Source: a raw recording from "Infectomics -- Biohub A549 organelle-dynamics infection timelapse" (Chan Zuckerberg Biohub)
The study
Live A549 human lung adenocarcinoma cells carrying a fluorescent organelle reporter and a viral-infection sensor were imaged in 3D over time on a combined label-free and light-sheet microscope. With this marker, uninfected cells (6 fields, well B1) and Zika-infected cells (MOI 5, 6 fields, well B2) were filmed.

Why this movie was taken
It is one uninfected control field, with no virus or vehicle added, for comparison with the Zika fields. Top panel: fluorescence, green = TOMM20 (mitochondria), magenta = mCherry infection sensor. From general knowledge, not the record, such sensors are anchored in the endoplasmic reticulum and move into the nucleus when cut by the viral protease. Bottom panel: label-free phase of the same field, one plane. 66 frames, 30 min apart, 3.5 to 36 h after the other wells were infected; 0.186 µm per pixel. Fluorescence is a projection that may not span the whole cell depth, at gamma 0.7 and fixed contrast; the brightest parts can saturate. Bleaching, drift and focus are uncorrected. Fields of one well may overlap. The field was not chosen for any event.

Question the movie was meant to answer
Without virus, how do the mitochondria, the sensor signal and the cells themselves behave over this period, and does anything change?

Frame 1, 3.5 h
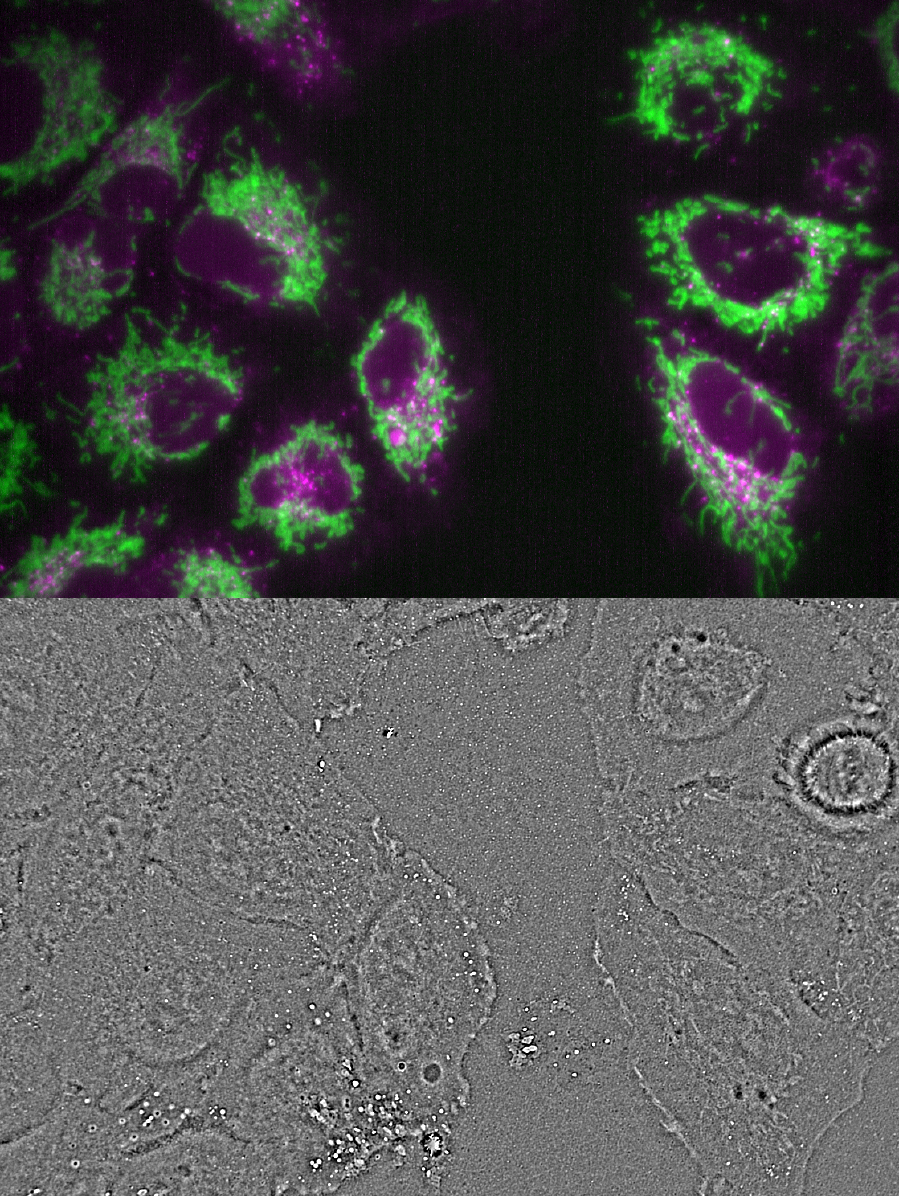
These A549 cells are flat, migratory lung epithelial tumour cells, growing here as two groups separated by bare substrate. TOMM20 sits in the outer mitochondrial membrane as a receptor of the protein-import complex, so it outlines a network that normally fuses, divides and travels along microtubules. The mCherry sensor should stay anchored at the ER unless a viral protease frees it to enter the nucleus. With no virus here, the movie asks how much both signals change through growth, division and ageing in culture alone.

The cells look healthy: most carry dense, tubular mitochondria around the nucleus, often heavier on one side, with short filaments reaching outward. In phase, thin lamellae spread well beyond this mitochondrial zone and meet the gap at ruffled edges. The sensor already gives a diffuse signal over many nuclei, plus bright juxtanuclear puncta. Nuclear mCherry at this level therefore cannot by itself mean infection; it may be leaked or unanchored reporter. The puncta are probably lysosomes, where mCherry resists degradation, though no lysosomal marker confirms this. One cell in the right-hand group is rounded, with sensor puncta but little TOMM20 in view; it could be in mitosis or dying, and later frames should tell.

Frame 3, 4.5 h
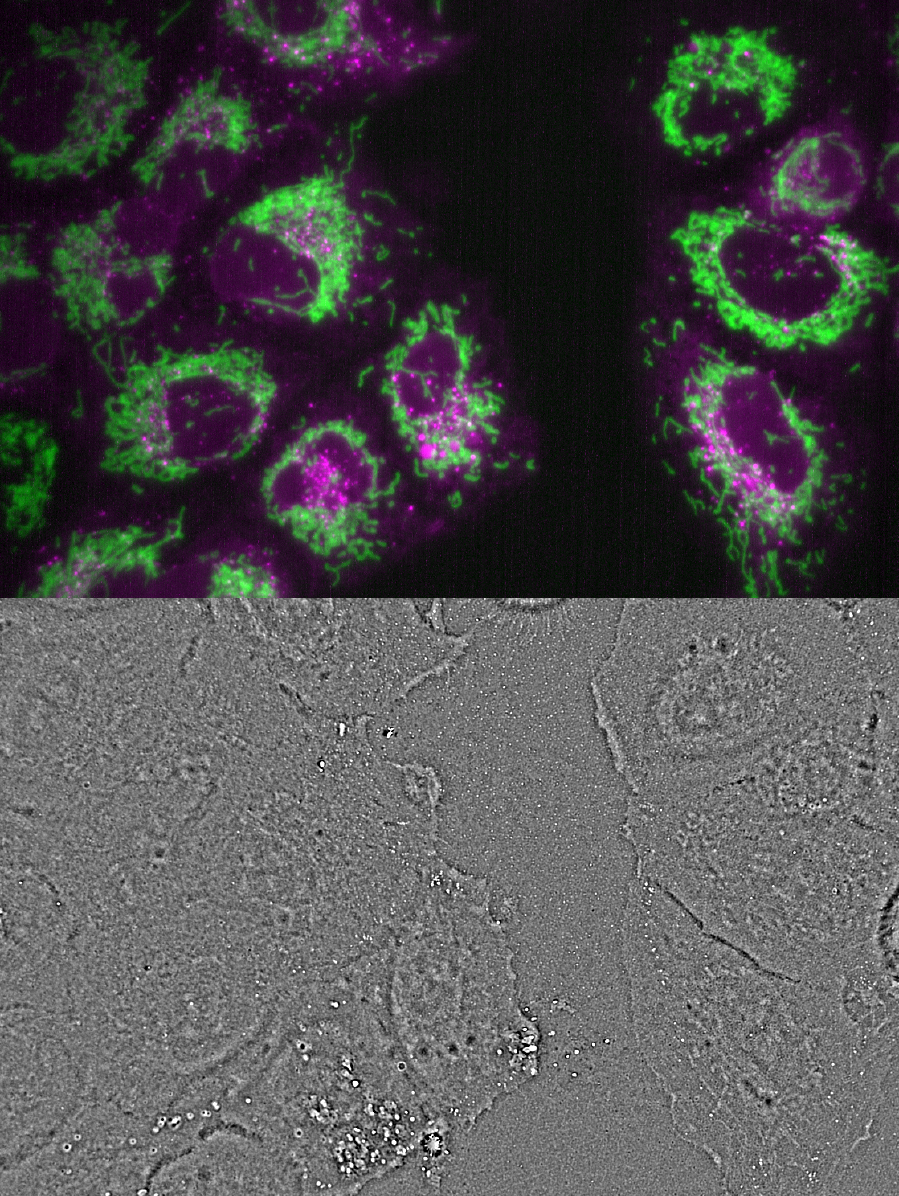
The rounded cell in the right-hand group was alive: by 4.0 h it has lost its thick refractile rim, and by 4.5 h it lies flat with a fine TOMM20 network around a smooth nucleus. Dying cells rarely re-spread like this, so mitotic exit is the best explanation. A second nucleus appearing beside it, cut by the field border, may be its sister, though no cleavage was seen. Its mitochondria were probably above the imaged depth while it stood tall. Dark curved rims at the field's right and top borders by 4.5 h suggest other cells rounding up.

The left-hand group pushes lamellae into the gap, which narrows, mostly at its upper part, by more than the shared sideways shift of both groups. Cells bordering the gap now have more separate TOMM20 filaments reaching into their lamellae, probably carried along microtubules as the cells spread; the networks stay tubular.

Diffuse nuclear sensor signal persists without a clear rise, which supports it being baseline.

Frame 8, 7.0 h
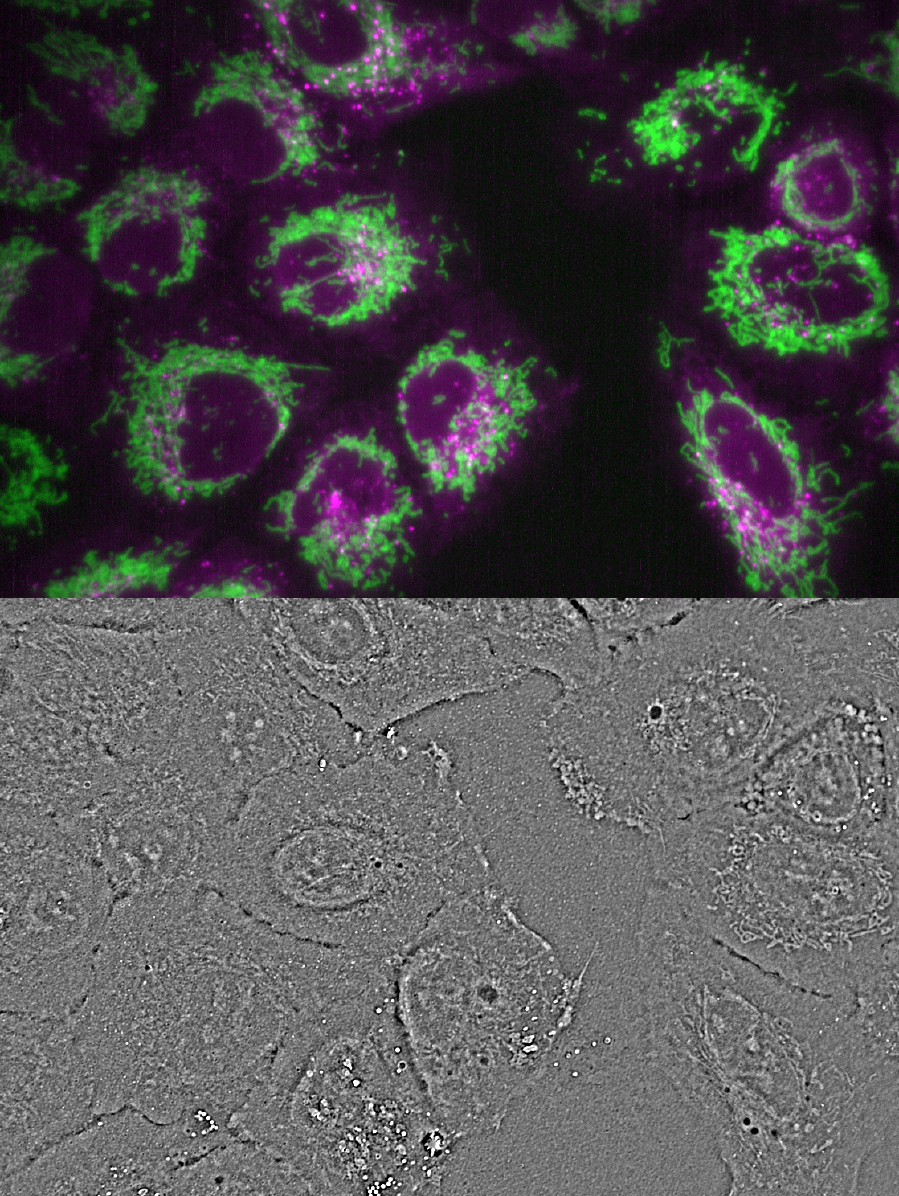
The cells both migrate and divide. At the far left a flat cell at 5.5 h has its mitochondria drawn over the former nuclear zone by 6.0 h, is a blebbing two-lobed body with separate dense chromatin masses at 6.5 h, and by 7.0 h is flat again with two TOMM20 patches beside separate nuclei. This is the first cleavage seen here, completed within about an hour, and the mitochondria form only a sparse rim around the lobes while it lasts.

The upper right-hand cell turns its front into the gap: it throws up a thick, folded ruffle at 6.0 h, then flattens into a broad lamella that by 7.0 h reaches the upper group, closing the gap there. Separate TOMM20 rods enter this side from about 6.0 h and more follow as the lamella flattens, so protrusion, presumably actin-driven, leads and mitochondria are carried in later.

Ruffling also seems to feed fluid uptake. In the left-hand edge cell a cup-like ruffle at 5.0 h is followed by a round vacuole beside the nucleus from 5.5 h; in the upper right-hand cell a vacuole appears in the lamella at 6.5 h and lies nearer the nucleus at 7.0 h. Macropinocytosis, known in KRAS-mutant cells such as A549, is the likely cause, though no closure was seen.

The rounded cell at the top border disappears after 5.0 h and two TOMM20 patches lie there by 7.0 h, possibly daughters. Nuclear sensor shows no clear rise.

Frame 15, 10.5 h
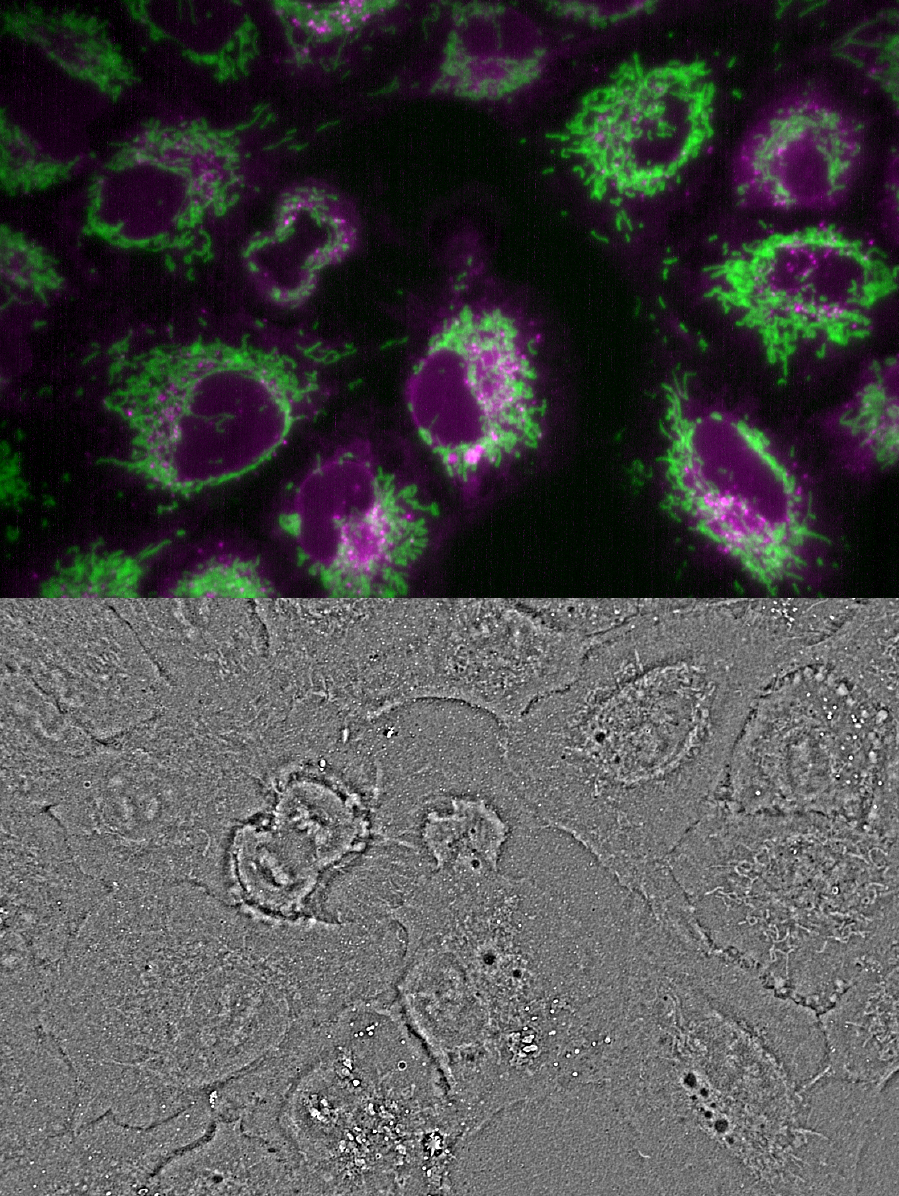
A cell in the left-hand group divides, and its chromatin and mitochondria can be followed through the cleavage. By 9.5 h it has drawn in and TOMM20 and sensor puncta cover its nuclear region, so it was probably entering mitosis. At 10.5 h it is a refractile, two-lobed body with a furrow, separate probable chromatin masses and fine retraction fibres. Its mitochondria form a thin rim around both lobes, so each daughter inherits a share. The fainter TOMM20 probably reflects mitochondria lying outside the imaged depth rather than loss. A second cell, cut by the left border, stands rounded on retraction fibres at 9.0 h and is flattening again by 10.0 h; it was probably mitotic too, though no cleavage lies in view.

The edge cell beside the dividing one moves its ruffle from the lower side at 7.5 h, to the gap-facing side by 8.5 h, to its upper end at 10.5 h, perhaps using space freed as its neighbour retracted. These ruffles carry diffuse sensor but almost no TOMM20.

The lower right-hand cell folds its edge at 9.5 h and holds several large vacuoles from 10.0 h, strengthening the macropinocytosis reading. Interphase networks stay tubular, with no clear nuclear sensor rise.

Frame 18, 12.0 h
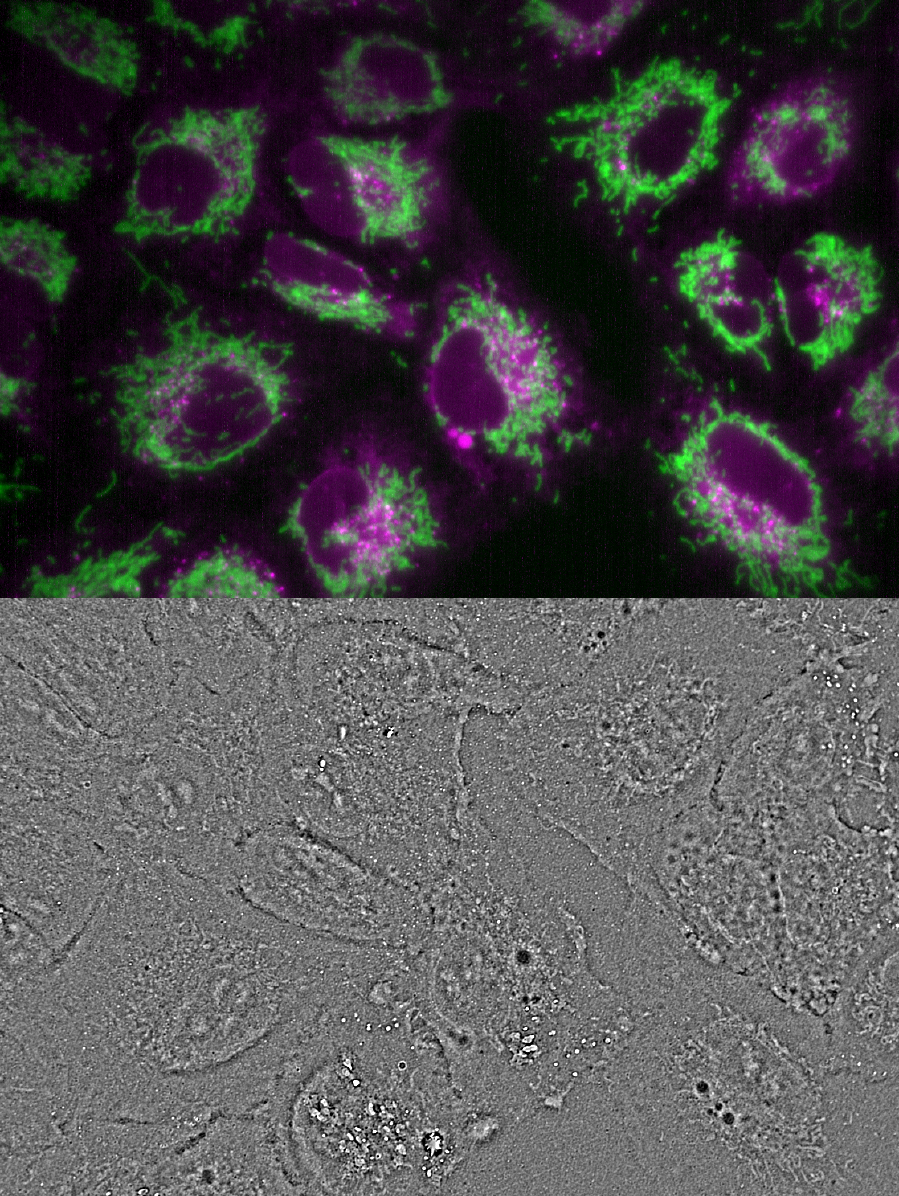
Two divisions finish in this interval, and the second runs almost start to finish within it. In the right-hand group a cell still flat at 10.5 h stands rounded on retraction fibres at 11.0 h, has split into two blebbing daughters by 11.5 h, and lies flat as a pair by 12.0 h. That speed supports the earlier reading of the re-spreading cell as mitotic exit.

When rounded, its mitochondria are short, separate rods at the periphery; the daughters rebuild dense crescents beside their nuclei by 12.0 h. In other cells, CDK1-driven Drp1 fission does this, which probably helps share the organelles.

The left-hand daughters re-spread by 11.0 h with TOMM20 bright again, favouring depth over loss. Their nuclei, where the mitotic chromatin region was dark, now hold diffuse sensor. A free, importable pool could explain this refilling without virus.

The upper daughter's lamella extends into the gap, while the edge cell's upper ruffle dwindles. That cell's sensor puncta gather into a larger round body, possibly by lysosomal fusion.

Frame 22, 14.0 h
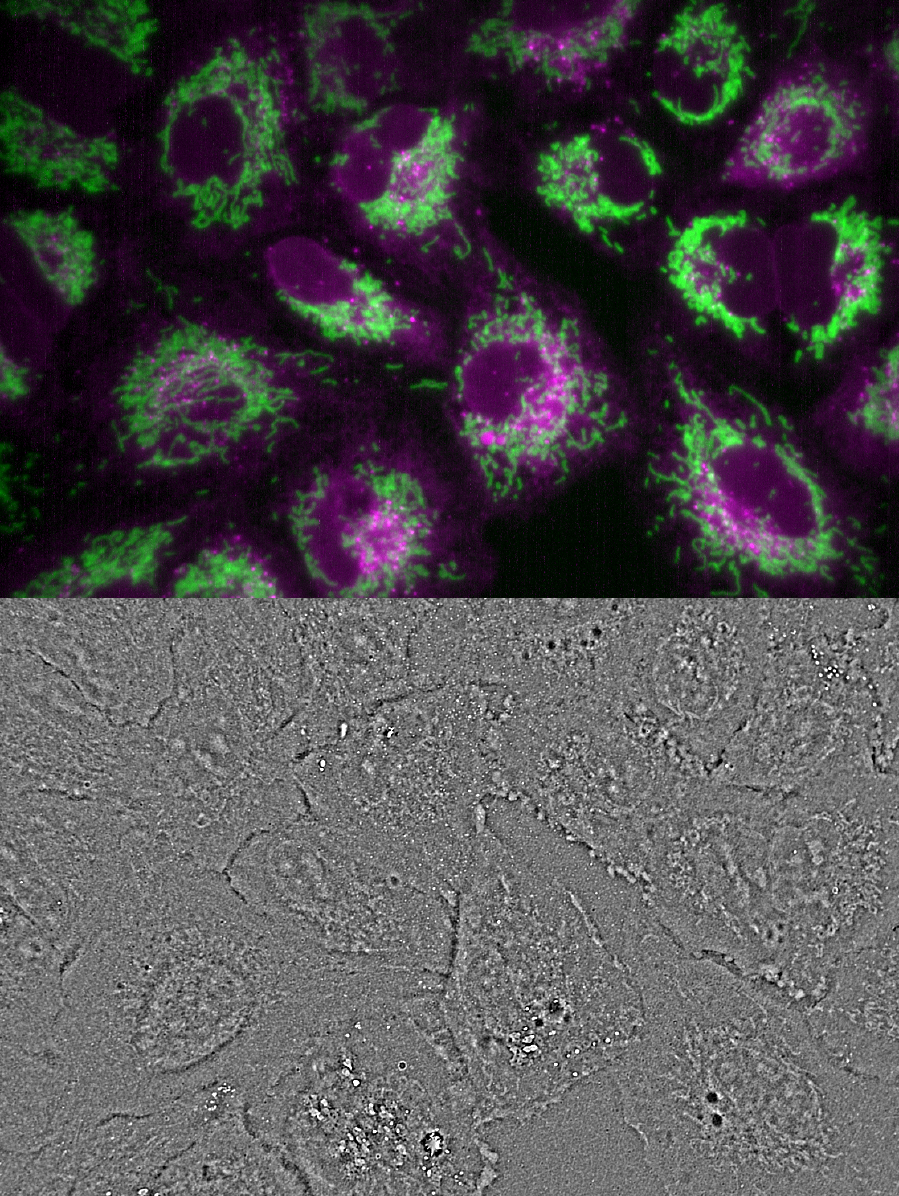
A third division runs through, in the cell bordering the upper gap. A flat cell with a mitochondrial ring at 12.0 h contracts by 12.5 h, is a tall refractile sphere on retraction fibres at 13.0 h, and has become two already flat daughters by 13.5 h. TOMM20 goes from tubules to loosened rods to scattered short pieces as it rounds. By 13.5 h tubules radiate around each small nucleus, and by 14.0 h they form crescents beside larger nuclei. This repeats the earlier sequence, so mitochondrial fragmentation here is a reversible part of mitosis rather than damage, probably reversed by renewed fusion.

The lower daughter spreads into the upper gap while the left-hand edge cell advances opposite, narrowing it from both sides. The earlier sister pair stay in contact, with nuclei facing each other and mitochondria cleared from between them to the far sides.

The edge cell's large sensor body repeatedly shows as one or two, so I would now favour clustering over fusion. Interphase nuclear sensor shows no clear rise.

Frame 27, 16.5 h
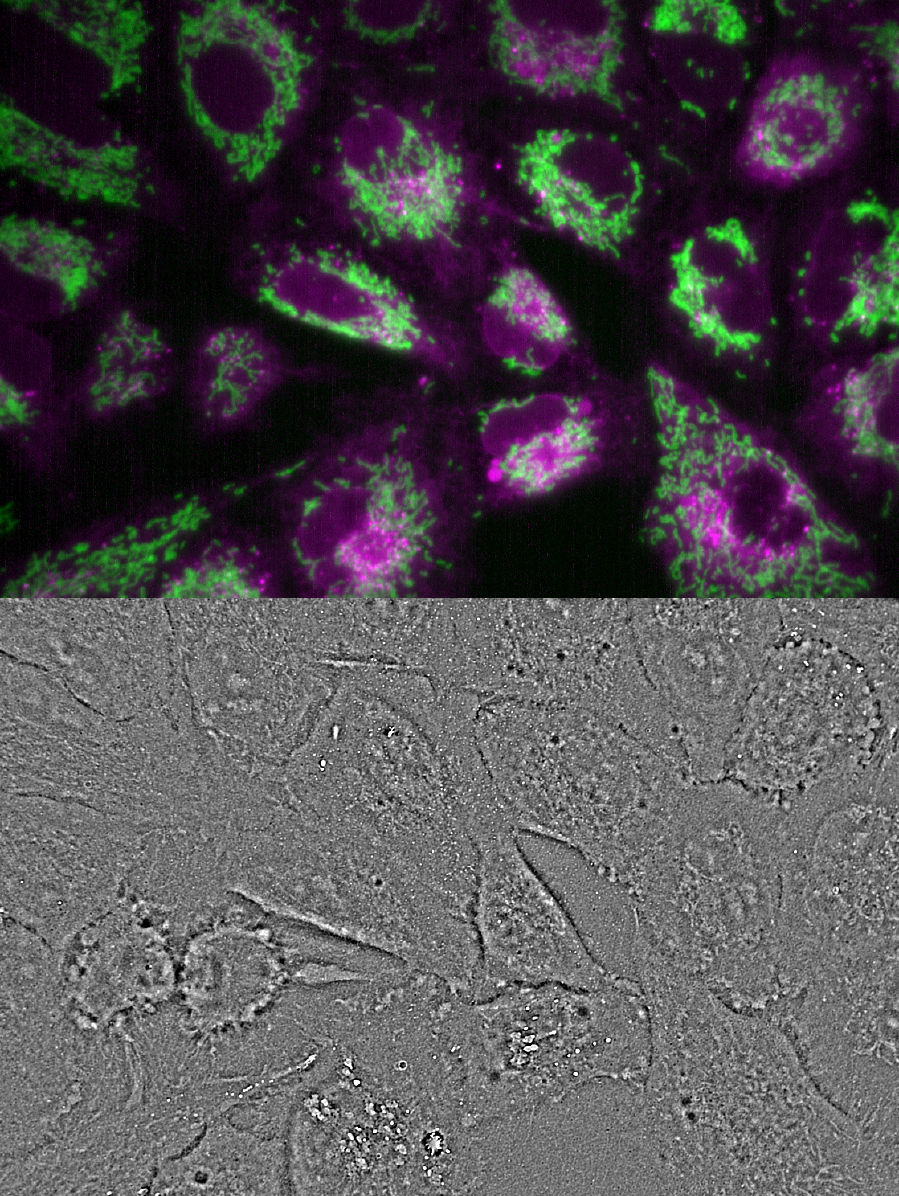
Two more cells divide, so proliferation continues without virus. The left-hand edge cell is flat at 14.5 h, a refractile sphere with short, scattered mitochondria at 15.0 h, and two daughters by 15.5 h. Each rebuilds a dense TOMM20 network to one side of its nucleus by 16.0-16.5 h, and diffuse sensor fills both nuclei, as in earlier divisions. The daughters are unequal: at 16.5 h the lower one covers about one and a half times the area, with about 1.4 times the TOMM20 signal and 1.7 times the sensor signal, and carries roughly twice as many large sensor bodies, including the brightest. Much of this may simply follow from the larger share of cytoplasm, with the bulkiest compartments falling to one side by chance.

The lower-left cell is still spread at 16.0 h, with mitochondria over its nuclear region, and is two blebbing daughters at 16.5 h, so rounding and cleavage were completed within 30 min. Its retraction reopens bare substrate, showing that division transiently undoes gap closure.

The earlier sister pair move apart. The lower right-hand cell extends toward the gap; its nuclear region becomes ragged, dark and overlain by mitochondria at 16.5 h, possibly early mitosis.

